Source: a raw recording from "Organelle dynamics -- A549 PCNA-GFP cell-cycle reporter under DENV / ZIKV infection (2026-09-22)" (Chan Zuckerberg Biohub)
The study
Live A549 human lung adenocarcinoma cells, endogenously tagged with PCNA-GFP, were left uninfected (well C2) or infected with dengue (C3) or Zika virus (C4), both at MOI 5, with 28 fields per condition. Seeding was 70,000 cells per well. Imaging was in 3D on the mantis correlative label-free and light-sheet microscope.

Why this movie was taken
It is one field of dengue well C3, part of a collection comparing organelle and cell-cycle markers with and without infection; it was not chosen for what it shows. Left panel: PCNA-GFP (white), a reporter of DNA replication foci in S phase. Right panel: label-free phase of the same field, one plane. 0.227 µm per pixel; 91 frames, 30 min apart, from 3 h to 48 h after infection, so virus was added before the first frame. Fluorescence is a projection that may not span the full cell depth, reduced in size, at gamma 0.55 and fixed contrast; the brightest parts can saturate. Bleaching, drift and focus are uncorrected. No channel reports which cells are infected, and events shorter than 30 min can be missed. Fields of one well may overlap, so they are not independent replicates.

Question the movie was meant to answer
How, if at all, do the PCNA signal, cell-cycle progression and cell appearance change over time in a dengue-exposed culture?

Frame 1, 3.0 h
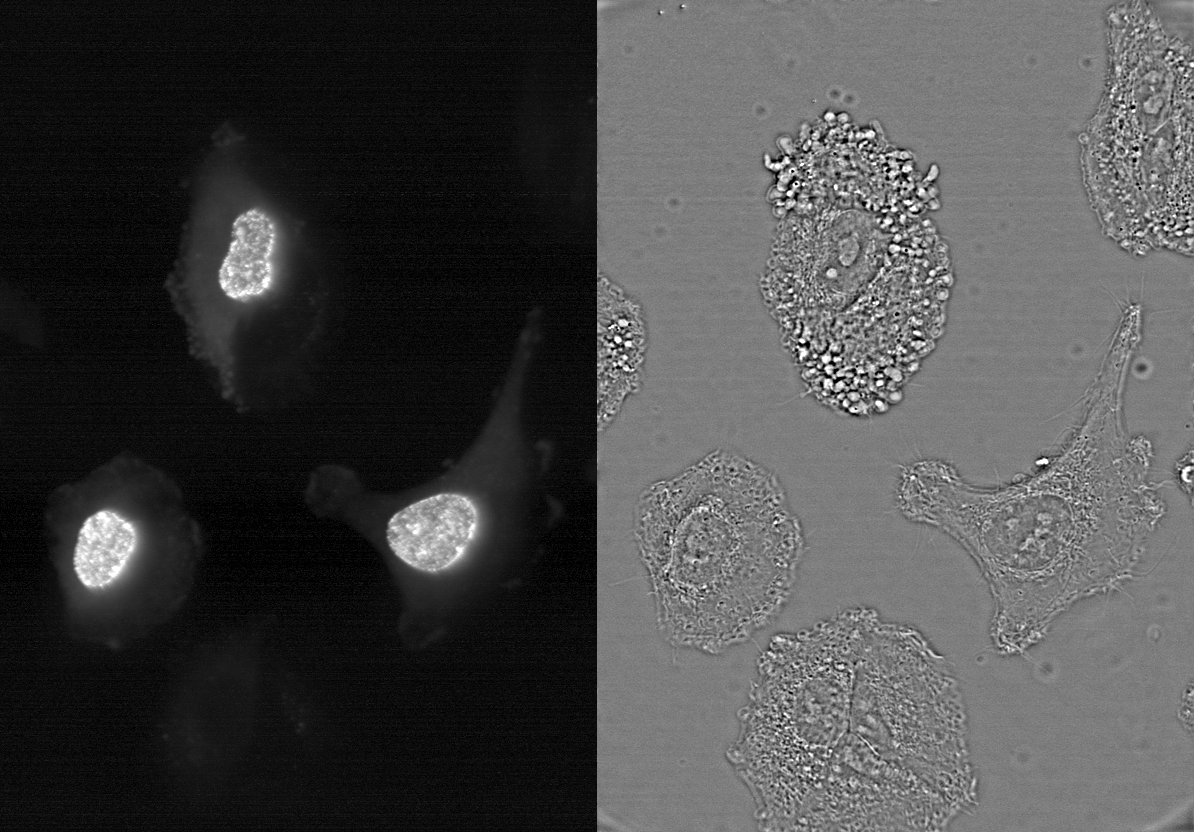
These are A549 lung epithelial cells, sparsely attached and three hours into exposure to dengue virus. PCNA is the sliding clamp that encircles DNA and tethers polymerases at replication forks. In G1 and G2 it is largely diffuse in the nucleus, while in S phase it gathers into foci whose pattern shifts as replication moves from euchromatin to heterochromatin. The tagged clamp therefore reports each cell's progress through replication. Dengue, by contrast, copies its RNA on remodelled ER membranes in the cytoplasm, so any effect on the cell cycle would probably be indirect.

Three cells are apparently in S phase: their nuclei are packed with PCNA foci, many lining the nuclear edge and surrounding darker, probably nucleolar, areas. That rim enrichment suggests mid-S, though a projection makes staging tentative. The adjoining cells below them and those at the upper margin have nuclei in phase but almost no PCNA signal; they may be quiescent, low expressers or untagged.

Most cells are well spread, with nucleoli and fine protrusions. The uppermost S-phase cell, possibly overlapping a PCNA-dim neighbour, lies among dense rounded bodies, either surface blebs or vesicles. At 3 h, viral replication has probably barely begun, so this could be stress unrelated to infection.

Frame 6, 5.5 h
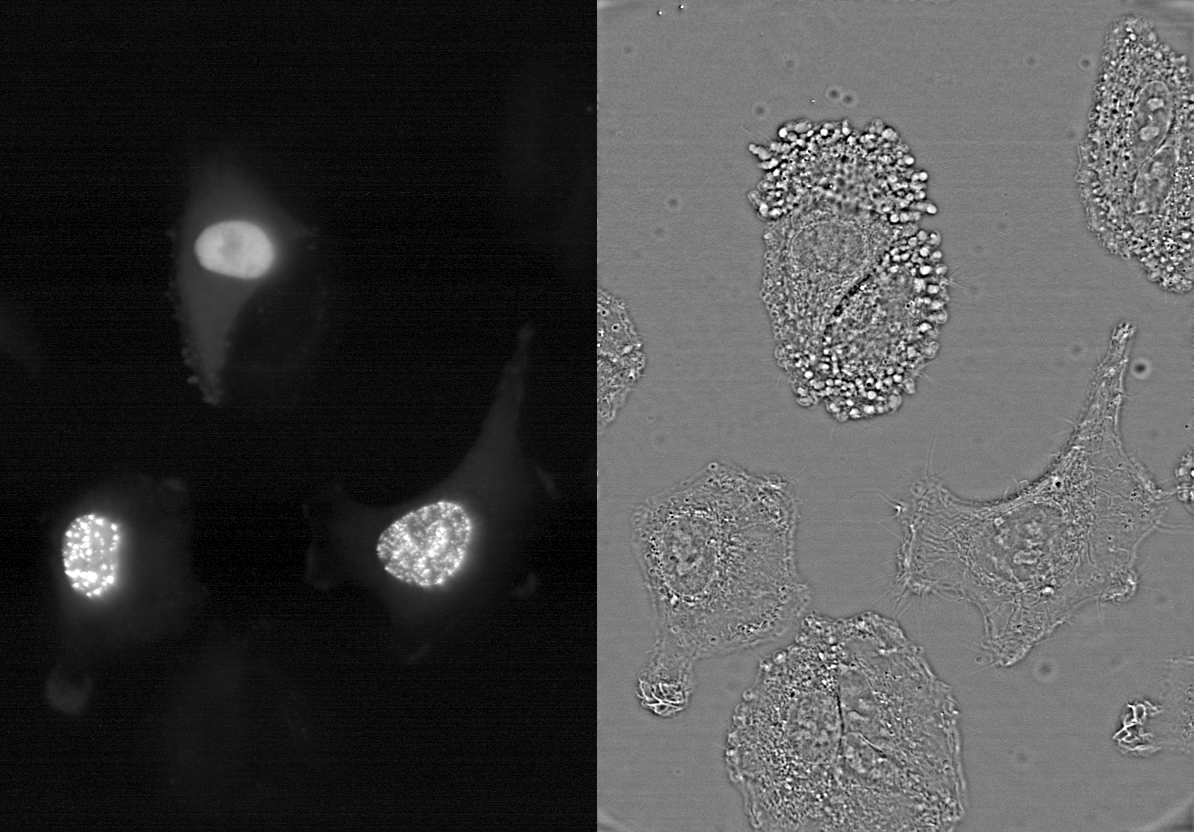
The three tagged cells are still copying their genomes in the normal order, and the uppermost has now finished. Its fine PCNA foci merge into fewer, coarser ones by 4.0 h, as expected when late-replicating heterochromatin is copied. Only a scatter remains at 4.5 h, and by 5.0 h PCNA is smooth across the nucleus except for a dark, probably nucleolar, region. The clamp has probably been unloaded as the last forks terminated, placing this cell in G2. It was therefore later in S at 3 h than the "mid-S" I suggested.

The left cell follows, its foci coarsening into large, separate clusters typical of late S, while the right cell remains in apparent mid-S. Dengue exposure has not visibly blocked replication so far.

The seam now visible beside the G2 cell confirms a PCNA-dim neighbour. The rounded bodies keep rearranging at the group's margins, favouring active surface blebs, yet the tagged cell completed S phase. The left cell has also pushed out a ruffled protrusion, so it remains motile.

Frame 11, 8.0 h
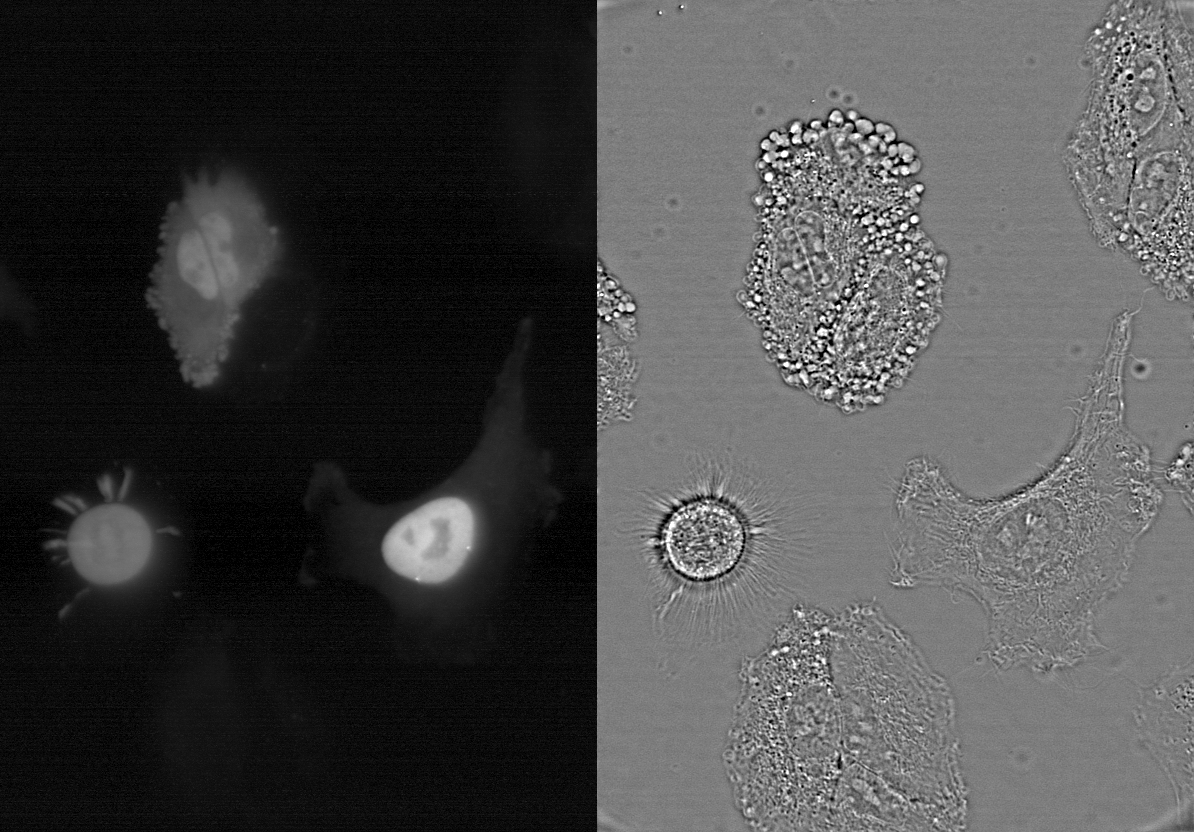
The tagged cells have moved from replication to division, so dengue exposure has not blocked mitotic entry here. By 6.0 h the uppermost cell has rounded and its PCNA fills the whole cell, showing that the nuclear envelope has opened. The dark bar at 6.5 h is probably the metaphase plate, its condensed chromatin excluding the clamp. Two daughters are present by 7.0 h, and from 7.5 h their closely apposed nuclei are re-importing PCNA, though much remains cytoplasmic.

The left cell lost its last foci around 6.0–6.5 h and its nucleolar voids by 7.5 h, a likely prophase sign. It is now rounded in mitosis, anchored by retraction fibres, some filled with released PCNA. Both G2 phases lasted only about 1–2 h. The right cell's foci collapsed into a few clusters beside its nucleoli and have almost gone, so it is ending S phase.

When the uppermost cell rounded, most blebs stayed on two PCNA-dim neighbours, correcting my count of one.

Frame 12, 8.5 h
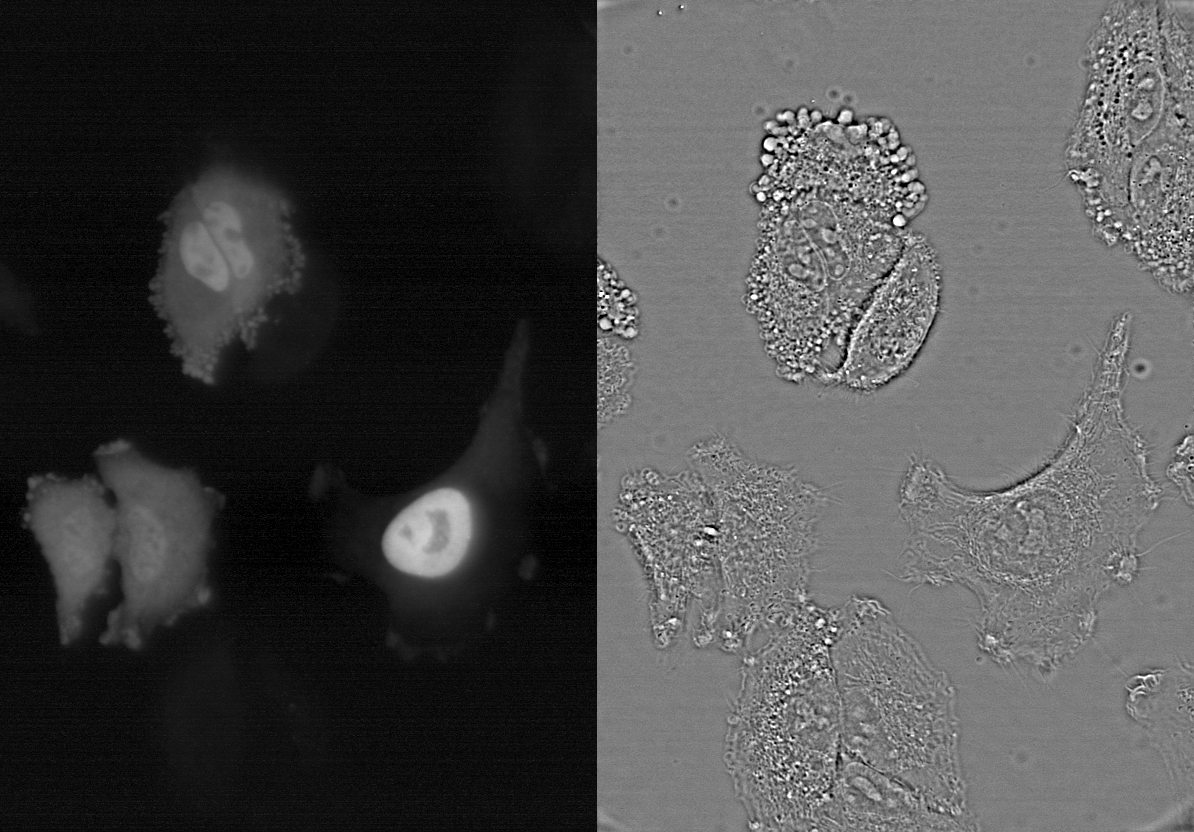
The left cell has divided, making it the second tagged cell to complete chromosome segregation in this dengue-exposed culture. Faint paired dark bands in the rounded cell at 8.0 h suggest that its chromatids were already separating. Within 30 min its two daughters have flattened and extended ruffled, blebbed edges. A compact, high-contrast structure between them is probably the midbody. Their PCNA is still largely cytoplasmic and the nuclei barely stand out, so the rebuilt envelopes have only begun to re-import it.

The upper pair is further into G1: its nuclei now concentrate PCNA and show distinct nucleolar voids. They remain tightly apposed with no boundary resolved between them, but the deep furrow that separated two bodies at 7.0 h makes two cells likelier than a binucleate one.

The right cell has lost its last obvious foci but keeps its nucleolar voids, consistent with entry into G2. Beside the upper pair, a PCNA-dim neighbour has contracted and lost most of its blebs, perhaps rounding for mitosis or simply retracting.

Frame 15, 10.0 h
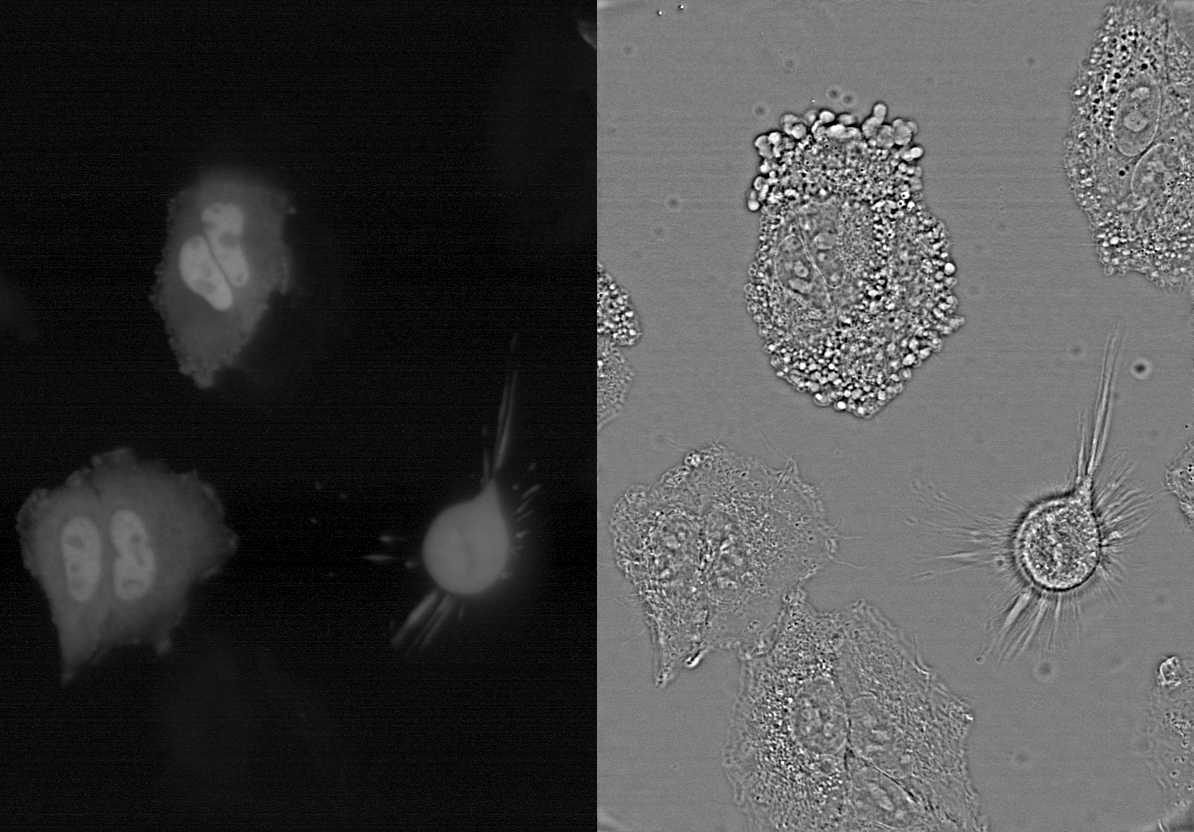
The last of the three tagged cells has now entered mitosis, so each has passed from S phase into division despite dengue exposure. The right cell's nucleus still held its PCNA at 9.5 h, although its nucleolar voids were blurring. Within 30 min the cell rounded up on retraction fibres and the clamp spread throughout it, showing that the nuclear envelope had opened. A faint dark band may be condensed chromosomes. Its G2 lasted roughly 1–2 h, like the others.

The contracted PCNA-dim neighbour was indeed in mitosis: at 9.0 h it formed two blebbing lobes joined by a narrow bridge, and by 9.5 h it had respread. Low PCNA signal therefore does not mean quiescence, making weak or absent tagging likelier for this cell. Its blebs subsided on rounding and returned at cytokinesis, probably as cortical tension and adhesion changed.

The left daughters have refilled their nuclei with diffuse PCNA around re-formed nucleolar voids, indicating early G1. The upper pair remains closely apposed, without replication foci.

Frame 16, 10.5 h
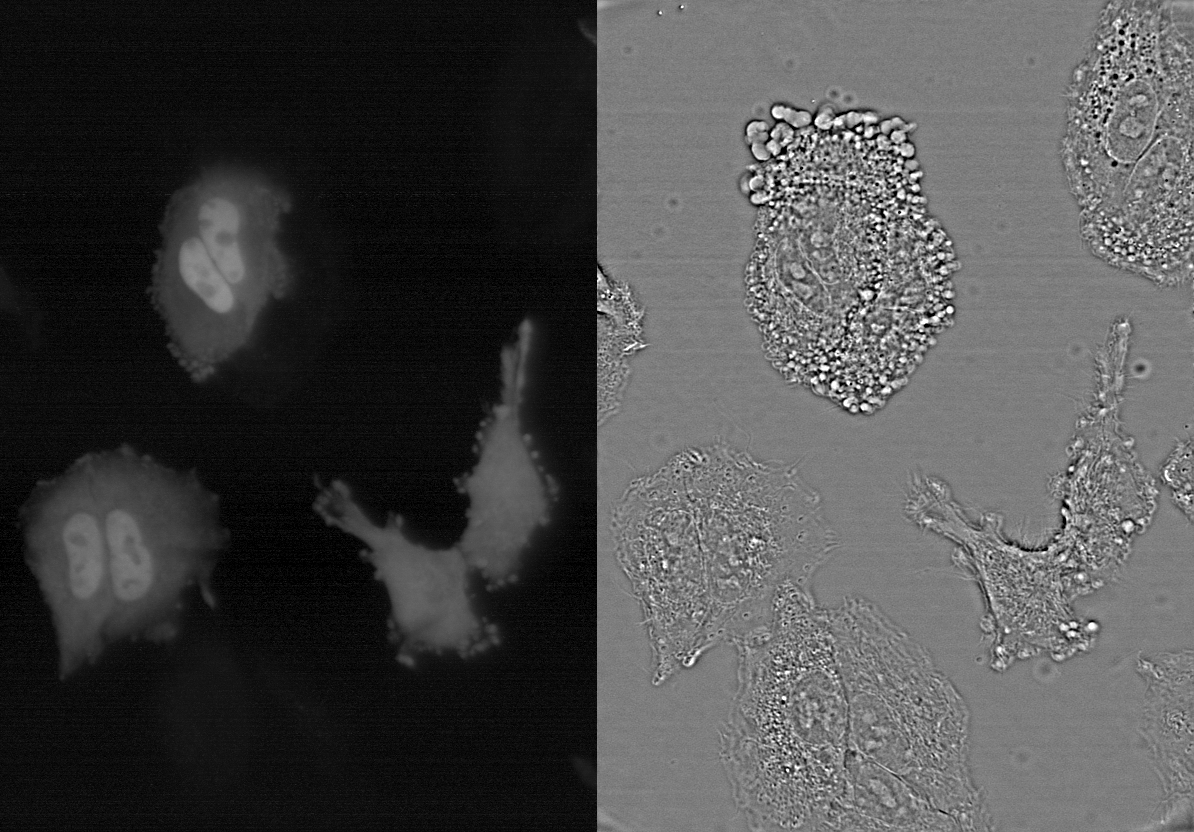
The right cell has divided, so all three tagged cells have now completed S phase, G2 and chromosome segregation in this dengue-exposed culture. Its nucleus was still intact at 9.5 h, so envelope breakdown, anaphase and furrowing took under an hour, with no sign of mitotic arrest. The daughters lie on either side of the faint dark band seen at 10.0 h, supporting its reading as the metaphase plate. PCNA still fills both cells evenly with no distinct nuclei, so nuclear re-import has barely become detectable. They still touch at a narrow junction, and abscission cannot be judged.

The daughters are respreading along the mother's old footprint: one extends up the long retraction-fibre bundle, the other along fibres on the opposite side. These adhesive remnants probably guide their protrusions, while the small marginal blebs probably reflect cortical contractility at mitotic exit.

Both older pairs keep diffuse nuclear PCNA without foci, consistent with G1.

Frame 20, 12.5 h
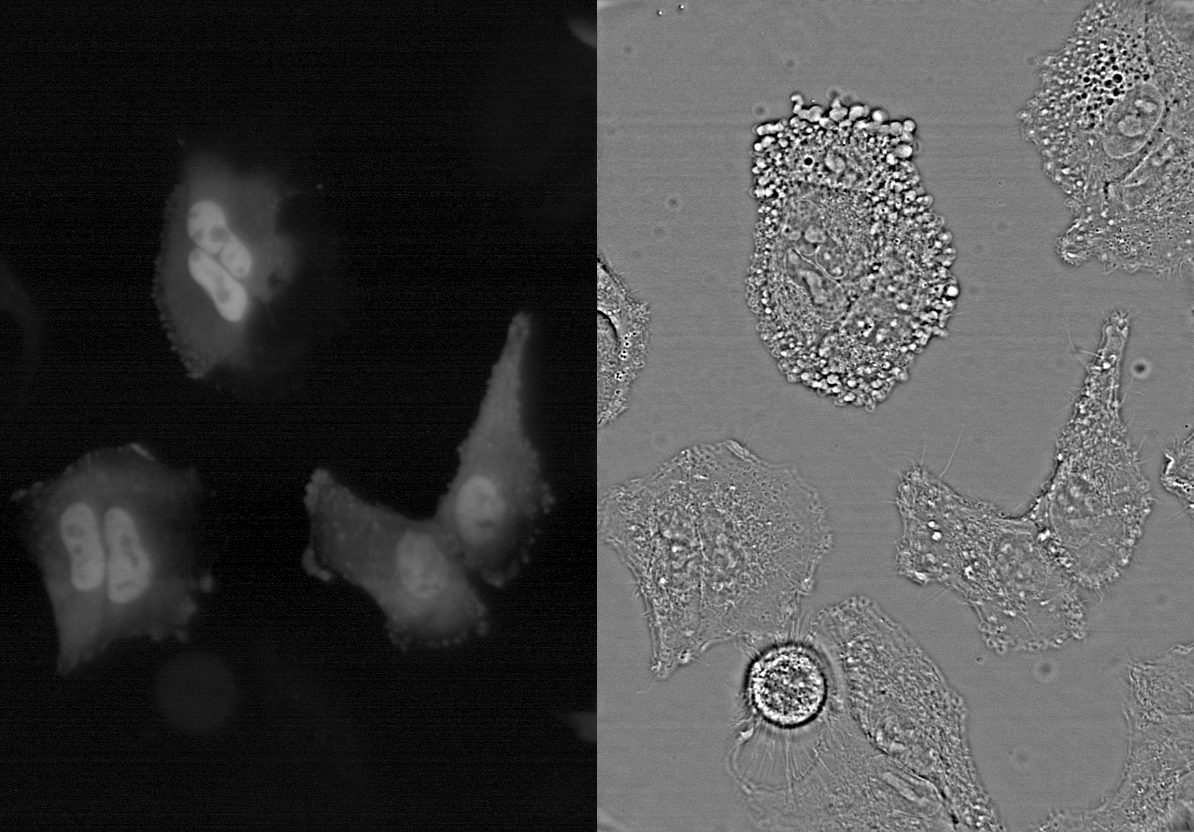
The right cell's daughters are rebuilding working G1 nuclei. Nuclear PCNA first stands out faintly at 11.0 h, more clearly in the upper daughter, and both nuclei exceed the cytoplasm by 12.5 h, with darker, probably nucleolar, areas. Import through the re-formed envelope therefore takes hours, whereas release at mitotic entry fell within one 30-min interval. Meanwhile their protrusions broaden and the upper arm's blebs subside, probably as adhesion is restored.

A PCNA-dim cell below the left pair has probably entered mitosis: it contracts at 12.0 h and is a sphere on retraction fibres by 12.5 h. Its faint, even signal could be weak tagging or autofluorescence concentrated by rounding. No metaphase plate is visible, so detachment or early death remains possible.

Older tagged pairs still lack foci. In the PCNA-dim cell at the upper margin, dark perinuclear bodies have become fewer and larger, probably vacuoles merging or swelling; whether dengue is responsible cannot be judged.

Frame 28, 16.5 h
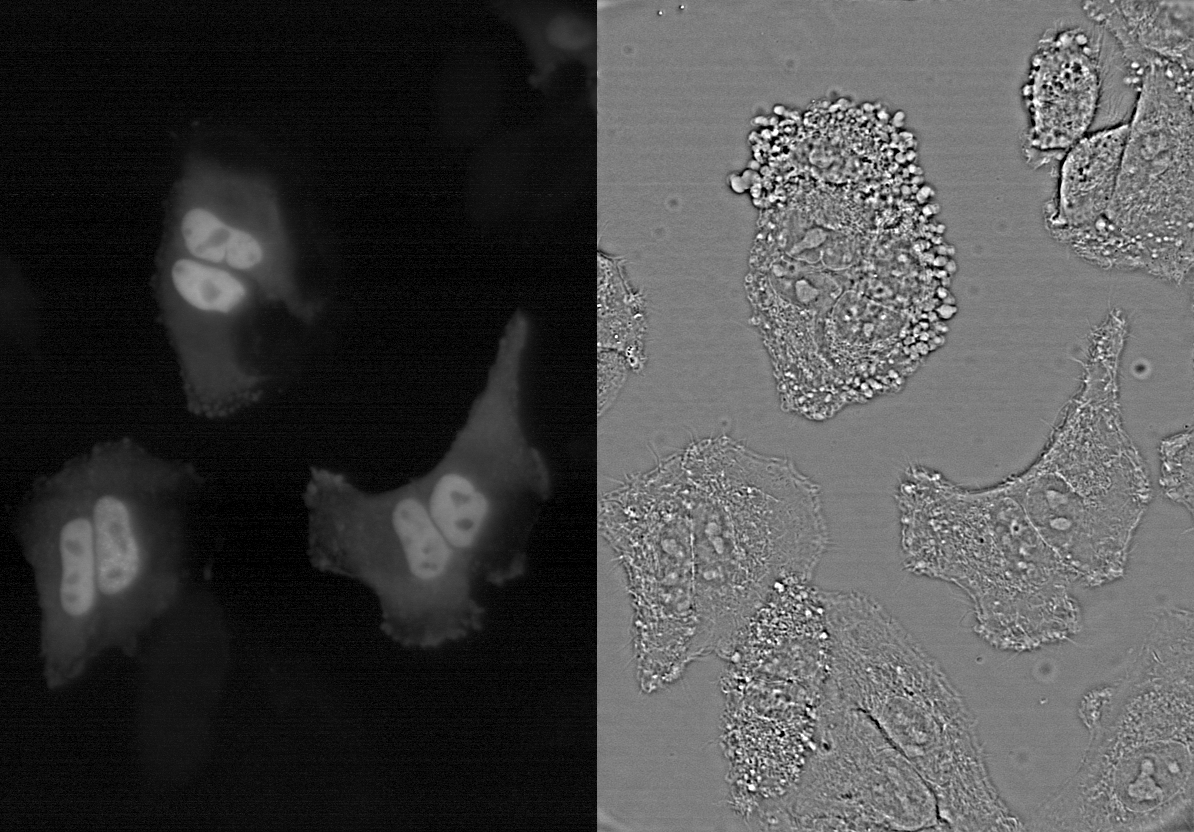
One daughter of the left tagged cell is probably beginning to copy its DNA again. Its nuclear PCNA, smooth through 16.0 h, is finely speckled at 16.5 h, as expected when clamps load at many early replication forks. That would put G1 at roughly 8 h, though one frame is tentative. Its sister and the older upper pair still lack clear foci. The right pair keeps importing PCNA, consistent with maturing G1, and one upper nucleus is distinctly lobed, perhaps from crowding or imperfect envelope reassembly.

A fourth tagged cell has divided at the upper margin. Its PCNA lies in a nucleus at 15.0 h, fills a rounded cell at 15.5 h and is returning to a daughter nucleus by 16.0 h, so mitosis still completes 16 h into exposure.

PCNA-dim cells divide too. The earlier sphere split in two by 13.0 h, and its progeny had respread with heavy blebbing by 14.0 h. The vacuolated upper cell rounded by 16.0 h and formed two daughters by 16.5 h, one carrying most of the visible dark bodies. Its vacuolation therefore did not prevent division, though its infection status remains unknown.

